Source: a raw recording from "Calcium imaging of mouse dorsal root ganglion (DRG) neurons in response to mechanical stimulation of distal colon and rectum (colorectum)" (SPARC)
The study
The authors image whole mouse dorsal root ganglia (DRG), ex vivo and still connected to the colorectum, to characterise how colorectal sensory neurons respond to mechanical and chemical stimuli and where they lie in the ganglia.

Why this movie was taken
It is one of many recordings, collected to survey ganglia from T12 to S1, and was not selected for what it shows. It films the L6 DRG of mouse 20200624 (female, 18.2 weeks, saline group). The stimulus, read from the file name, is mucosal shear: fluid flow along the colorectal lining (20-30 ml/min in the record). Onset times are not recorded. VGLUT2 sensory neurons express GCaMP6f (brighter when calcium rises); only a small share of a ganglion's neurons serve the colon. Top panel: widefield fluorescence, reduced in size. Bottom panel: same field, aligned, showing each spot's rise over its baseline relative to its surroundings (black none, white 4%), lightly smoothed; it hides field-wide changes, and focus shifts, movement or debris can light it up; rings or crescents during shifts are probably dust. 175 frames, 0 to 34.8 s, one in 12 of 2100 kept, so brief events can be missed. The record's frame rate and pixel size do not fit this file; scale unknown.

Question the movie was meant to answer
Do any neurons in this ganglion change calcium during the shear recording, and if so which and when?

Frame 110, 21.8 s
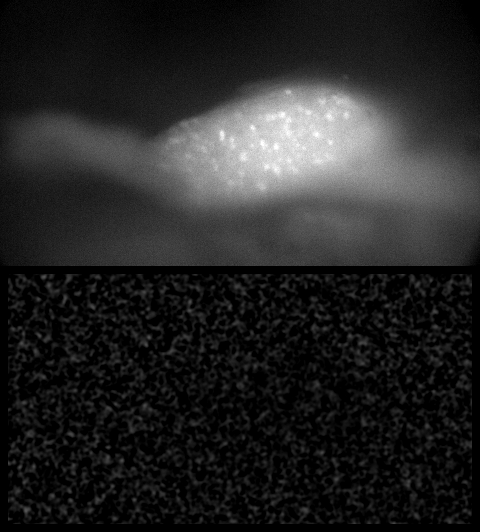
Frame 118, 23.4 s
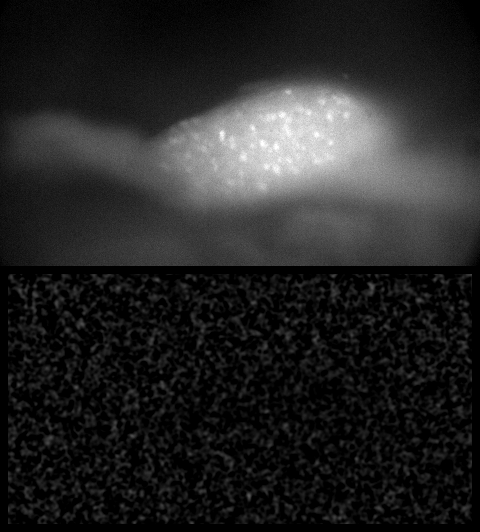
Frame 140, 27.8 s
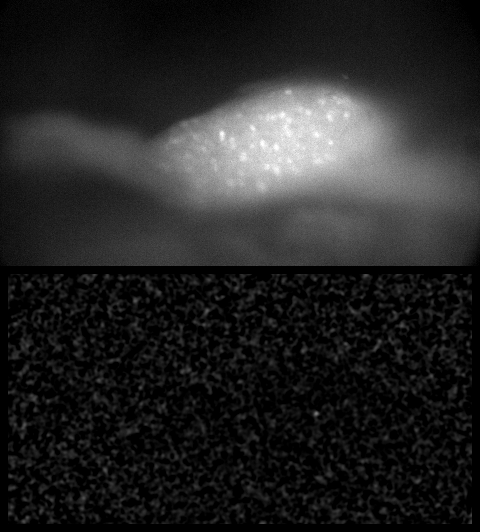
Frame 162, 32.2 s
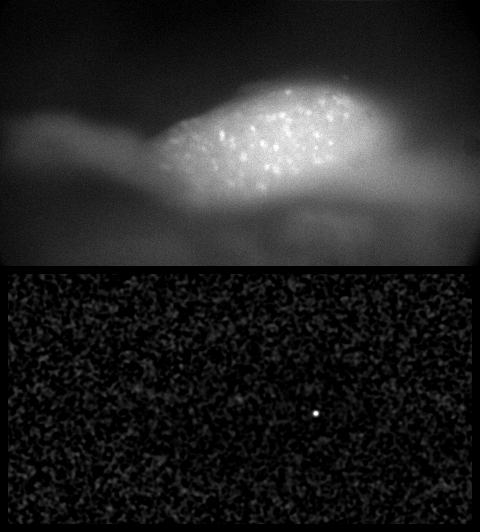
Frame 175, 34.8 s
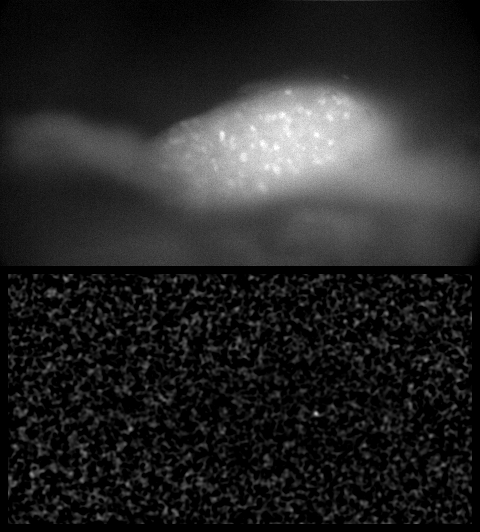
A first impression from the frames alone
A single neuron switches on with the second tissue shift (probable end of flow) and ignores the first. Seen: a compact, soma-sized point appears in the change map at 26.4-26.8 s, strengthens at one fixed place, saturates the 4% scale and is still present at 34.8 s; no other site does this. The notes measured a one-step whole-ganglion shift at 26.4-26.6 s, opposite to the shift at 4.6 s, and no lasting rise in any soma after the first shift. Known: some mechanosensory endings fire when a stimulus is removed, and colon mucosal afferents fire briefly to light stroking (PMC6288476). Inference: this may be an off-responding or direction-selective colon afferent. It could instead answer the nerve being tugged, a change in chemistry or temperature when flow stops, or fire spontaneously. A constant-flow survey scored only during the stimulus would miss such a cell.

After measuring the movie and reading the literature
One gut-ganglion neuron lights up as flow ends
In one of three flow recordings of a mouse ganglion, one small sensory nerve cell brightened slowly within about half a second of the tissue movement that probably marks the end of fluid flow in the colon, but it stayed dark at that moment in the other two recordings, so a chance burst explains it about as well as a response to flow stopping.

The claim that this neuron answers the end of flow failed its only available repeat test: the event occurs in 1 of 3 L6 shear recordings. In the other two the same tissue step leaves the site at baseline, although the recorded event, added to those movies, would stand at 36-38 noise units in focus and 5-6 even when heavily blurred. The distension run in this plane is silent too.

The event itself is real. A soma-sized spot that cannot be told from background for 26 s begins to brighten at 26.4 s, climbs for about five seconds to 8% and is falling by the end of the film. It stands 37.6 noise units above the field, the next site 4.2; after the first tissue step the same measure gives 1.2. It is in the raw panel, its bright neighbours change by less than 1%, and it fades while the tissue stays displaced, so the change map, registration, focus and debris are poor explanations. A spike train in one VGLUT2 neuron is the natural, inferred reading.

The ganglion steps one way at 4.4-4.6 s and the other way at 26.4-26.6 s, at the same frames in 3 of 3 L6 shear runs. The paper says one program runs camera and valves. Flow probably ran between those steps; no log proves it.

Against a step-triggered response: a ramp fit puts the onset at 26.0 s, before the shift, and the first raised frame comes one kept frame before the first displaced one; only full-rate frames could settle the order. In Lyr1, where nearby cells are blurred, a faint bump follows the start of flow and nothing follows its end; chance could give this, but if it is the same cell it is not off-selective. Of six clear rises in the L6 shear movies, only this one falls near the second step, and T12 and T13 cells fire at scattered times. For it, there is only the timing, a roughly 5% coincidence noticed afterwards.

I give about 45% to irregular spontaneous firing, 40% to firing triggered once by the end of flow or its consequences, 12% to a slow effect of flow itself, and 3% to artefact. A repeatable off-type colon afferent is about 8%. Cause, mechanism and even colon innervation of this cell are untested.

The parts of the source paper I read describe no offset responses; its rapid-rise criterion might miss so slow an event. The earlier survey and a review describe brief responses to flow or stroking. What is left as new is one unrepeated event. The decisive test is all 2100 frames, repeated flow steps at one focus, and a logged valve signal.

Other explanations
Spontaneous or irregular firing (about 45%). For: 0 of 2 repeats. In an event census of 5 shear movies, 13 rises of at least 2.6% in 2.4 s (a cut-off chosen after seeing the list) fall at scattered times; of 6 in the L6 movies only this one falls near the second step. T12 and T13 cells fire before, during and after the presumed flow. Against: close timing and a flat 26 s baseline.

Delayed or cumulative response to 22 s of flow (about 12%). For: slow climb; in Lyr1 the tissue drifts from about 24.5 s. Against: no repeat in 2 of 2.

Nerve or ganglion tug (part of the 40%). For: the ganglion moves. Against: Lyr2 steps about 0.3 px against about 0.2 px here, and the distension run moves more, both without response.

Cell that responds to flow onset. A 1.5-2% bump lies at the same place in Lyr1 at about 5.6-8 s, with no rise at 26.5 s. It ranks 5th of 150 sites; 0.9-1.7% of random windows match it, and several windows were examined. Suggestive only; if it is this cell, it contradicts off-selectivity.

Focus, movement, dust or debris (about 3%). Neighbours unchanged, fixed compact disc, and the signal falls while the tissue stays displaced.

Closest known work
Nearest opened: PMC7991386 (most read): same preparation and stimuli, neurons classed by response to shear and distension; no offset class in the parts read. What is left as new: one unrepeated slow event near the probable end of flow.
PMC6513768 (opened, passages): same laboratory, 791 colorectal afferents, 29% of L6 ones mucosal, few spikes to seconds-long stimuli, 27 s recordings; no offset response in the passages read.
PMC6288476 (opened, passages): review; mucosal afferents are silent at rest and give a brief burst to light stroking. It cites ferret vagal gastric mechanoreceptor discharge during contraction and relaxation (reference title only). Here the event is slow, prolonged and only after flow.
PMC11017743 (opened, passages): spontaneous calcium events in DRG somata in vivo, in pain models; same kind of signal, no colon or flow.
PMC3791392 (abstract opening only): stretch-activated firing of colon spinal afferent endings.
Off responses of mechanoreceptors are known in general (background knowledge); four searches showed none for colonic shear in the titles and abstract openings returned.

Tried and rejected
First script failed on a missing module and one timing script on an empty selection; both rerun. First registration jumped between lattice positions in the distension movie; the gradient-based one still jumps there in part, so its upper-edge signals were not interpreted; the soma's own 2 s bins stay within about 0.5%. In the census most 2.0-2.5% rises lie at the ganglion margins and look like noise, so only rises of at least 2.6% were counted. Large slow signals near x=329, y=101 in Lyr1 and Lyr3_2 were not pursued. A Lyr1 cell at x=245, y=190 rises after the first step (peaks 5.8 and 12.5 s, z 13-17): the same measure does detect a flow-period responder. Lyr1 and Lyr2 distension and T13 distension were not opened (limit of 5).

